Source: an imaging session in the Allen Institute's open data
# Busiest with nothing to see: inhibitory neurons in the upper visual cortex of a resting mouse

A strong visual pattern might be expected to recruit inhibition in the visual cortex. In this mouse it mostly did the opposite. High-contrast moving stripes lowered the activity of 85% of the inhibitory neurons recorded and raised it in only 8%. The population was more active during six minutes of plain grey screen than during any block of stimuli.

The way the cells recovered was as surprising. Fast stripes suppressed them most deeply, yet recovery began within a fraction of a second. Slow stripes suppressed them less but held them down afterwards. Full recovery took several seconds, so the contrast of one stimulus left a trace through the next two or three.

## The circuit and the experiment

Cortical inhibitory neurons fall into a few families. Parvalbumin (PV) cells inhibit the cell bodies of excitatory neurons, and somatostatin (SST) cells inhibit their dendrites. VIP cells mainly inhibit SST cells, which inhibit them in return. Lamp5 and Sncg cells make up most of the rest, and Lamp5 cells are especially common in layer 1.

In this five-month-old male mouse, the calcium indicator jGCaMP8s was targeted to all inhibitory neurons, so any assignment of a cell to a family below is a guess. Eight planes in primary visual cortex, each 400 µm across and lying 35 to 305 µm deep, were imaged about 9.5 times a second for 63 minutes. They span roughly layers 1 to 3. They held 501 cell bodies with a clear signal, after possible double sightings were set aside. Activity is given as ΔF/F, the fractional rise in fluorescence above a cell's own low baseline. Zero means a cell is near its quietest, which need not mean silent.

The mouse had no task. It watched 1,094 drifting gratings, each lasting two seconds and followed by one second of grey, in eight directions. One 14-minute block varied contrast from 5% to 80% at a drift rate of one cycle per second (1 Hz). The next varied drift rate from 1 to 15 Hz at 80% contrast. Six minutes of grey followed, and then both blocks ran again. On 26 occasions a grating was left out, and these blank trials serve as the reference. The mouse fidgeted often but moved forward faster than 1 cm/s for less than 1% of the hour.

The logged stimulus times ran 20 seconds ahead of the neural responses and were corrected. Contrast, rate and direction labels were reconstructed from condition numbers and checked against the responses, though absolute directions remain assumed.

## Strong gratings turn most inhibitory cells down

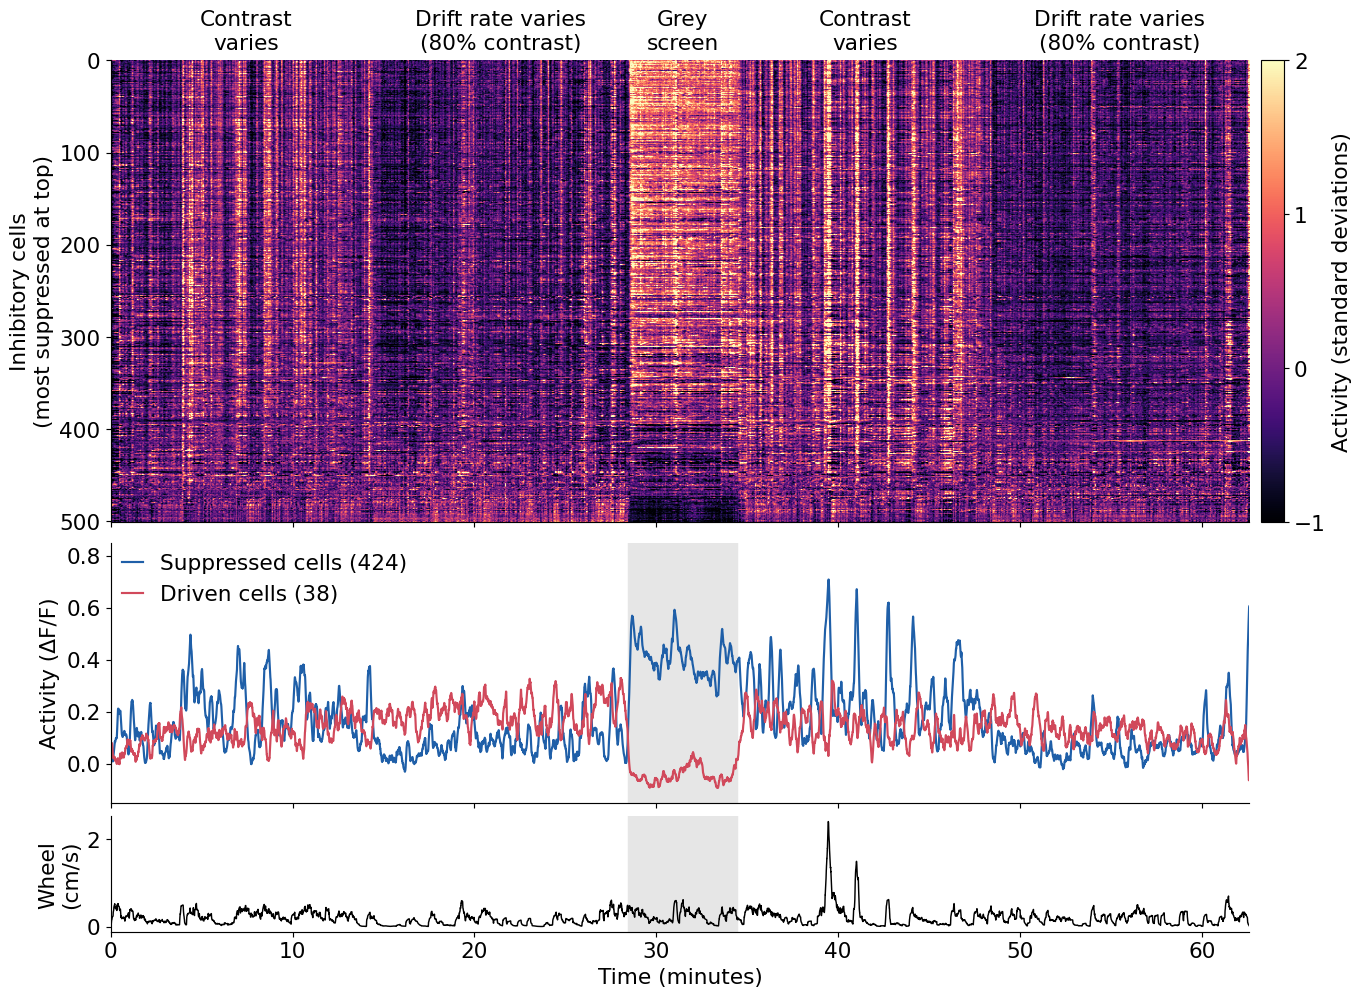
The grey period stands out as a bright band across most of the population. Compared with blank trials, 424 of the 501 cells were less active during the last second of the gratings in the drift-rate blocks. I call these the suppressed cells. Their mean activity fell from 0.34 to 0.03, and the typical cell lost 22% of its fluorescence. Only 38 cells, the driven cells, became more active. Narrow tuning hides few others: even when each cell was given its favourite high-contrast grating, chosen on separate trials, only 69 rose reliably above their blank level.

The grating thinned out a dense pattern of activity. In a typical half second of grey screen, 65% of cells stood clearly above their own floor. That share was 37% during a strong 1 Hz grating and 18% during an 8 Hz grating. On grey, 180 cells stayed above their floor more than nine-tenths of the time, which suggests continuous firing. On top of their resting level, suppressed cells produced about five distinct calcium surges a minute, each about 1.6 seconds wide. Driven cells produced about two.

The suppression is robust. Of the cells identified as suppressed in one half hour, 99% moved the same way in the other. Counting dim cell bodies as well gave 82% suppressed, and subtracting the entire glow of the surrounding tissue still left 74%. Suppression was present in the stiller half of trials, and the mouse moved about as much on grey as in the contrast blocks. One observation fits less well. In the 20 seconds before the very first grating, the suppressed cells averaged only 0.09, against 0.41 in the long grey period. The baseline is uncertain that early, and extending it back from later minutes gives 0.24. Part of their high resting level may still depend on previous stimulation or on the animal's state.

Suppression by strong gratings is known in VIP cells (Millman and colleagues, 2020) and in Sncg and some Lamp5 cells (Bugeon and colleagues, 2022). But VIP cells are only about a fifth of the inhibitory cells in these layers, and Bugeon's study, using brief gratings up to 60 degrees wide, found most families predominantly excited, PV cells almost exclusively so. Unless the labelling here is very uneven, the suppressed majority must reach well beyond VIP cells, probably to Lamp5 cells near the surface and perhaps even to PV cells.

One possible mechanism is the withdrawal of excitation. Compared with small stimuli, large ones reduce both the excitation and the inhibition that cortical neurons receive (Ozeki and colleagues, 2009; Adesnik, 2017). Inhibitory cells that live on local excitation should fall when the network around them falls. The gratings here probably filled the screen, but excitation would have to drop below its blank-screen level, and no excitatory cells were recorded to confirm this.

## A small, deeper group rises with contrast

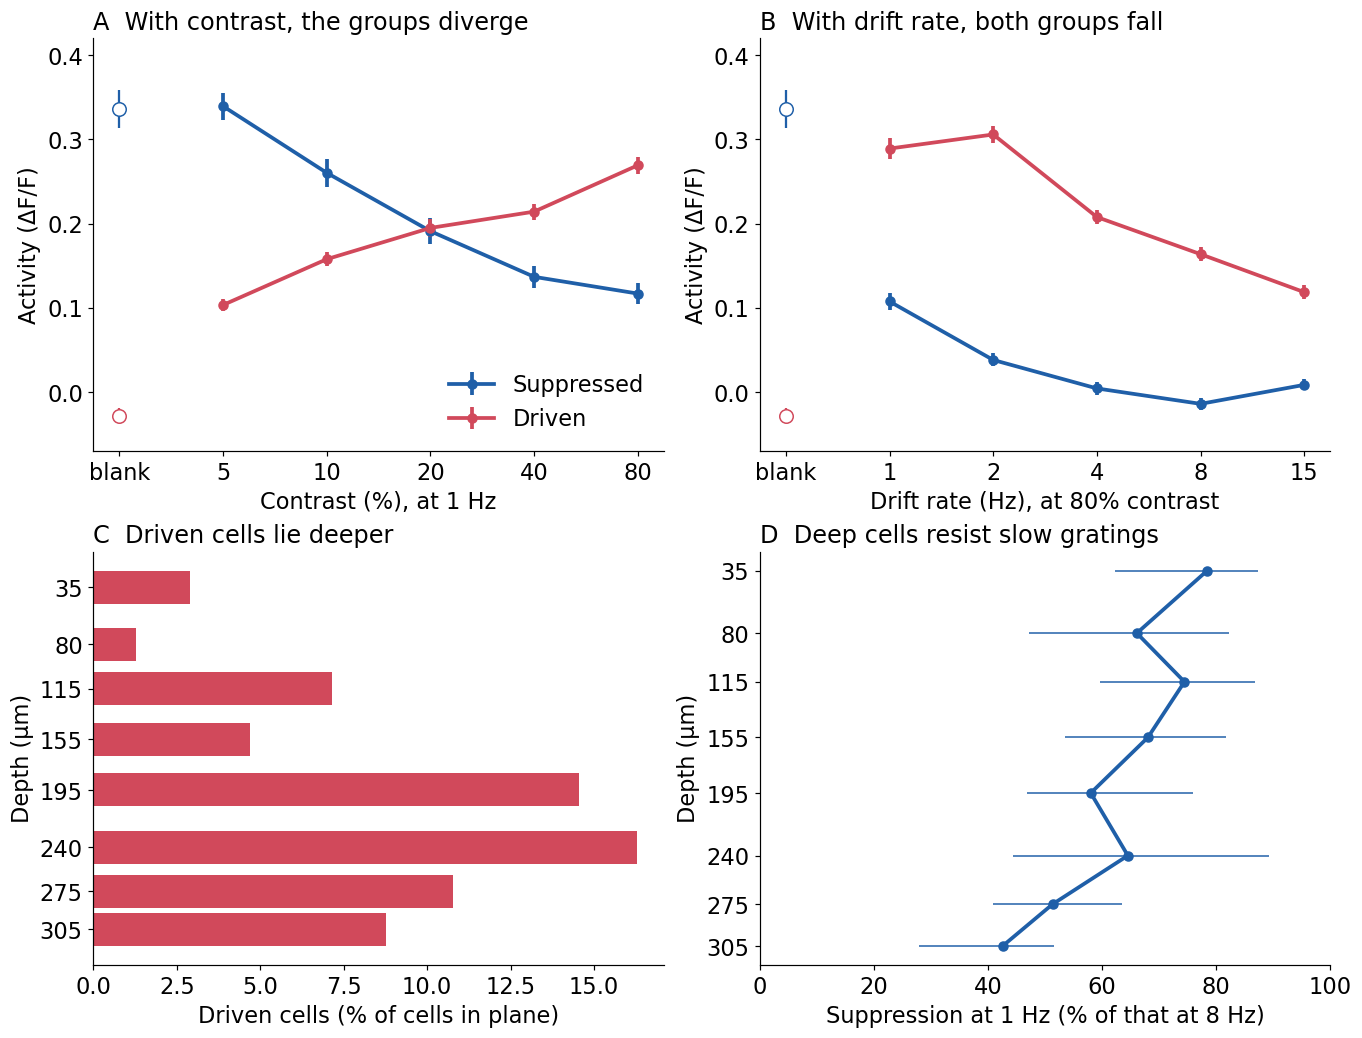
As contrast rose, the two groups moved like a seesaw (panel A; error bars are standard errors across trials). Suppressed cells averaged 0.34 at 5% contrast, the same as on blank trials, then 0.26 at 10%, 0.19 at 20% and 0.12 at 80%. Driven cells climbed from −0.03 on blank trials to 0.10 at 5% and 0.27 at 80%. The faintest grating thus gave the driven cells over 40% of their full response while leaving the majority, on average, untouched.

Driven cells were scarce near the surface (panel C). They made up 3 of 147 cells in the top two planes, or 2%, and 27 of 220 cells at 195 µm and below, or 12%. Suppressed cells were the majority everywhere, at 74% to 89% of each plane.

The driven cells look like SST cells, which are rare in layer 1 and respond well to large, high-contrast gratings. The seesaw resembles the opposed tuning that Millman and colleagues measured in SST and VIP cells in separate mice, although their SST cells responded only at high contrast. Here both sides appear together in one patch of cortex, and one side outnumbers the other eleven to one.

## Fast drift breaks the seesaw

If the driven cells simply inhibited the rest, suppression would be deepest when they were most active. It was not (panel B). Driven cells peaked at 0.31 with 2 Hz drift and fell to 0.16 at 8 Hz and 0.12 at 15 Hz. The suppressed cells fell too, from 0.11 at 1 Hz to −0.01 at 8 Hz and 0.01 at 15 Hz. Three-quarters of them reached their lowest level at 8 or 15 Hz, whereas 26 of the 38 driven cells preferred 1 or 2 Hz. The mouse fidgeted less during fast gratings, but the pattern held in still trials.

Fluctuations between repeats of the same grating gave a mixed answer as well. With movement accounted for, the two groups were weakly opposed in the contrast blocks, with a correlation of −0.15. In the drift-rate blocks they rose and fell together, at +0.24.

Depth mattered here (panel D, medians and middle halves of cells). At 35 µm, a 1 Hz grating already achieved 78% of the suppression that an 8 Hz grating produced. At 305 µm it achieved only 43%. Superficial cells were turned down by any strong grating, while the deepest cells needed fast drift to be turned down fully.

My guess is that slow gratings supply some excitation that offsets the suppression, especially near the input layer, and that fast gratings supply little. Alternatively, a few cells could do the inhibiting at high rates. Eleven driven cells did prefer 8 or 15 Hz, and others may lie below the imaged volume. Either way, the average activity of the driven group does not alone set the depth of suppression.

## Fast gratings let go sooner

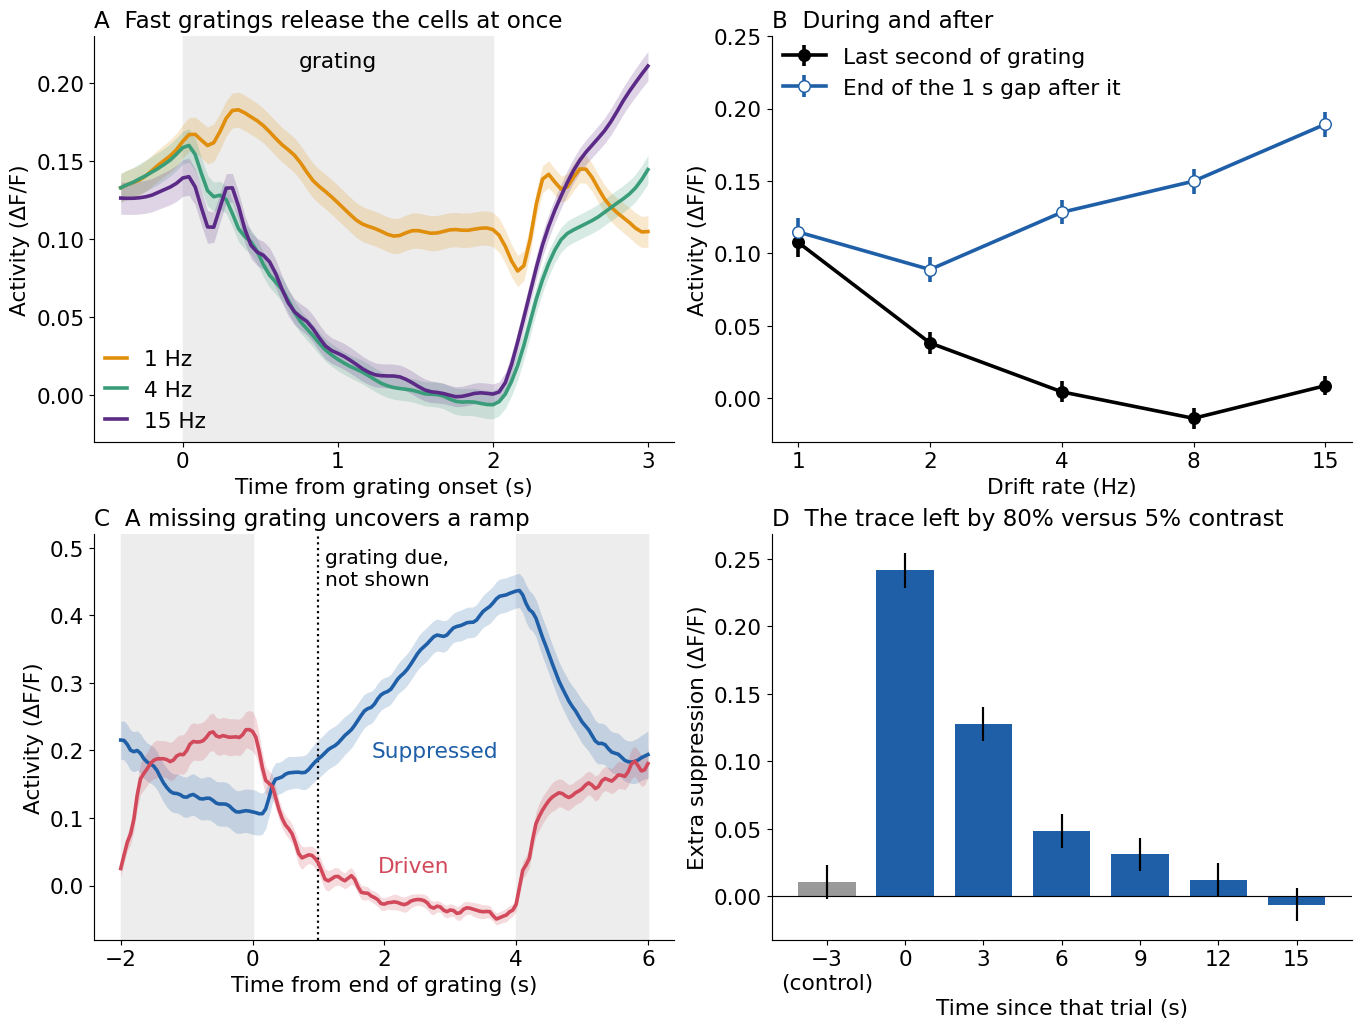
When a 15 Hz grating vanished, the suppressed cells began to rise within about 0.15 seconds (panel A). By the end of the one-second gap they had climbed from 0.01 to 0.19, about half their level on prolonged grey. After a 1 Hz grating they made almost no net recovery, starting at 0.11 and ending at 0.11. The order of the two conditions therefore reversed between the grating and the gap, and it did so in 290 of the 424 cells. At the end of the gap, 287 cells were reliably more active after the fast grating and only 23 after the slow one. The reversal appeared in both half hours and in still trials. The difference shrank to 0.03 during the next grating.

Recovery did not simply mirror the depth of suppression (panel B). Gratings at 4 Hz and 15 Hz pushed the cells to the same floor, but the cells ended the gap at 0.13 and 0.19 respectively. A sluggish indicator would blur such differences and could not reverse their order. The prompt rise is also too quick for a change in blood flow.

The end of a slow grating set off a brief ringing. The population dipped at 0.2 seconds, peaked at about 0.33 seconds, and peaked again at about 0.6 seconds before sagging back. That spacing corresponds to roughly 4 Hz. It resembles the rhythm near 5 Hz that familiar stimuli evoke in mouse visual cortex (Gao and colleagues, 2021), although two cycles at this frame rate cannot establish that it is the same rhythm.

Two processes probably overlap. One holds the cells down only while the stimulus is present, and is strongest for fast drift. The other builds up most under slow drift and outlasts it. The second could be adaptation of the excitatory input, or slow inhibition through GABA-B receptors. It is suggestive that the gap level was lowest after 2 Hz gratings, the ones the driven cells liked best.

## The cells remember seconds, but not the hour

Blank trials exposed the slow recovery (panel C). The suppressed cells rose from 0.11 at the end of a grating to 0.19 one second later and 0.44 after four seconds. The driven cells lost most of their response within the first second. The usual one-second gap is therefore not a resting baseline. Measured against it, a 5% grating appears to excite 446 of the 501 cells, although the suppressed group does no more than it would have done on a blank screen.

VIP cells are known to ramp up when an expected image is omitted (Garrett and colleagues, 2020). The ramp here showed no step at the moment the grating was due. At the start of the one long grey period it continued for at least eight seconds and overshot before settling. Slow release from suppression could explain this without any need for expectation.

Each grating accordingly shaped the responses to its successors (panel D). An 80% grating lowered activity by 0.24 relative to a 5% grating during its own trial. It still lowered activity by 0.13 during the next trial, by 0.05 two trials later and by 0.03 three trials later. The population thus carries an inverted running average of recent contrast, halving about every three seconds.

Recovery speed was a stable trait of each cell. One second after a fast grating, the median cell had made 42% of its four-second recovery, with nine in ten cells between 14% and 103%. Their ranking held from one half hour to the next, with a correlation of 0.79, and they formed a continuum without clear classes. Slow cells also had slower spontaneous fluctuations, so some of this memory may reflect how they handle calcium.

Over the hour, the suppression did not wear off. The 80%, 1 Hz grating appeared in all four blocks and held the suppressed cells at 0.10, 0.13, 0.13 and 0.09, always 0.18 to 0.26 below that block's blank trials. The driven cells varied more, at 0.25, 0.35, 0.29 and 0.23, but showed no steady decline. The focal planes drifted by 6 to 11 µm, so small slow changes should not be trusted.

## Cell for cell, the driven few tell gratings apart best

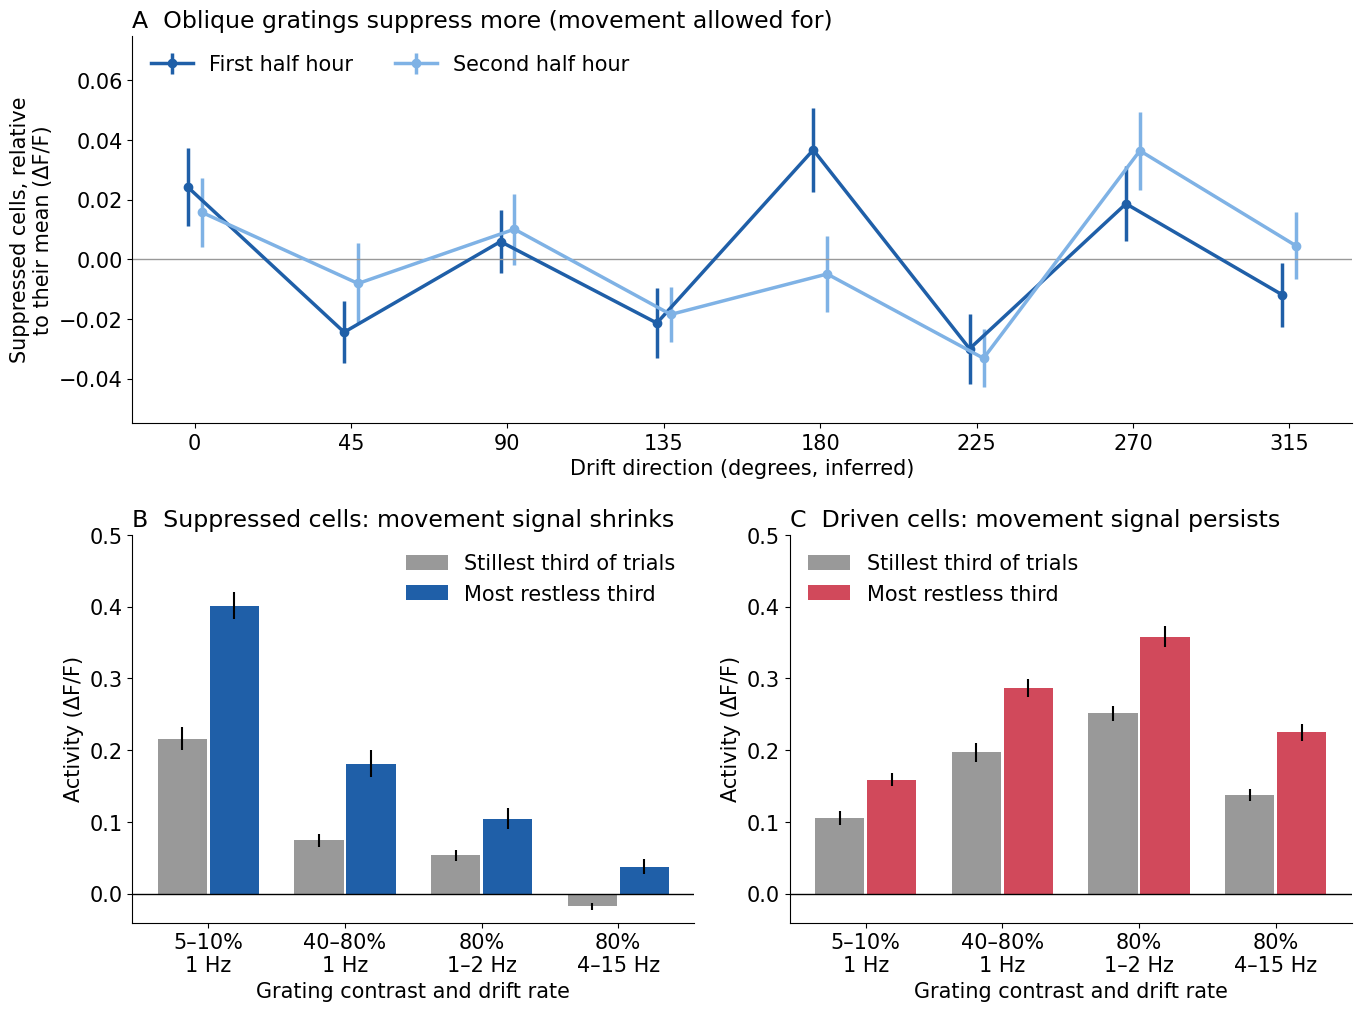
All 38 driven cells were tuned, broadly, and more to the orientation of the stripes than to which way they moved. The typical cell kept 85% of its best response when the motion reversed and 58% when the stripes turned through a right angle. Their preferences were spread around the circle. Among suppressed cells, 305 were also tuned, but weakly. The eight directions explained a median 5% of their trial-to-trial variance, against 18% in driven cells. The 38 driven cells identified which direction a strong, slow grating had taken on 88% of held-out trials, where chance is 12.5%. Random sets of 38 suppressed cells managed 40%, and the best-tuned 38 about two-thirds. All 424 together managed 82%, so the majority held nearly as much information, spread thinly.

The suppressed cells did share one bias (panel A). The gratings taken to be oblique pushed them 0.04 lower than horizontal and vertical ones. The difference had the same sign in all four blocks, survived allowance for movement, and exceeded every one of 5,000 shuffles. It is about a sixth of the effect of going from 5% to 80% contrast. Driven cells leaned the same way, by 0.02, which again argues against a simple seesaw. Broadly tuned inhibitory cells probably average over many excitatory neighbours, and so inherit any local excess of cells that prefer horizontal and vertical edges.

Millman and colleagues found that VIP cells share a preference for one direction at low contrast, especially during running. Here 271 suppressed cells favoured the same direction at 5–10% contrast. But over the session the mouse moved about twice as much during that direction as during the others, and allowing for movement left no more agreement than chance. This mouse does not confirm the result.

## Strong gratings mute the signal of movement in the majority

Even small movements reached these cells. Across 340 brief twitches of the wheel, 324 suppressed cells and 33 of the 38 driven cells became more active, while 46 suppressed cells became less so. Groups that contrast pulled apart were thus lifted together by movement. The most active stretches of the whole hour included the mouse's two short walks.

The stimulus set the size of this effect (panel B). Under faint gratings, suppressed cells averaged 0.22 in the stillest third of trials and 0.40 in the most restless third. Under strong, fast gratings the same comparison gave −0.02 and 0.04. With similar amounts of movement, the difference had shrunk from 0.18 to 0.05. The driven cells went the other way (panel C): their difference grew from 0.05 under faint gratings to about 0.10 under strong ones.

Arousal-related input, such as acetylcholine, is a likely source of the lift. A cell held well below firing threshold would pass on little of that input, and a cell already firing would pass on more, which would explain both changes without any special gate. Without a measure of pupil size, movement and arousal cannot be separated here, and brain motion may add to the briefest changes.

## What this suggests about the circuit

In this one mouse, upper-layer inhibition had two unequal parts. A large group was busy on a blank screen, followed the animal's movements, and reported by its decline how much contrast had been seen in the last several seconds. A small, deeper group was quiet at rest, responded promptly to gratings, and signalled their orientation and direction more reliably.

A plausible reading is that strong, extended patterns switch the cortex from widespread background inhibition to more selective inhibition by a few cells. Calcium in cell bodies does not measure the inhibition that targets receive, however, and some suppressed cells probably inhibit mainly other inhibitory cells. Whether excitatory neurons end up more or less restrained remains open. The sharpest test would be to learn the molecular identity of these same cells. The reading offered here predicts that the driven few are mostly SST cells, and that many of the deep cells suppressed by fast drift are PV cells.

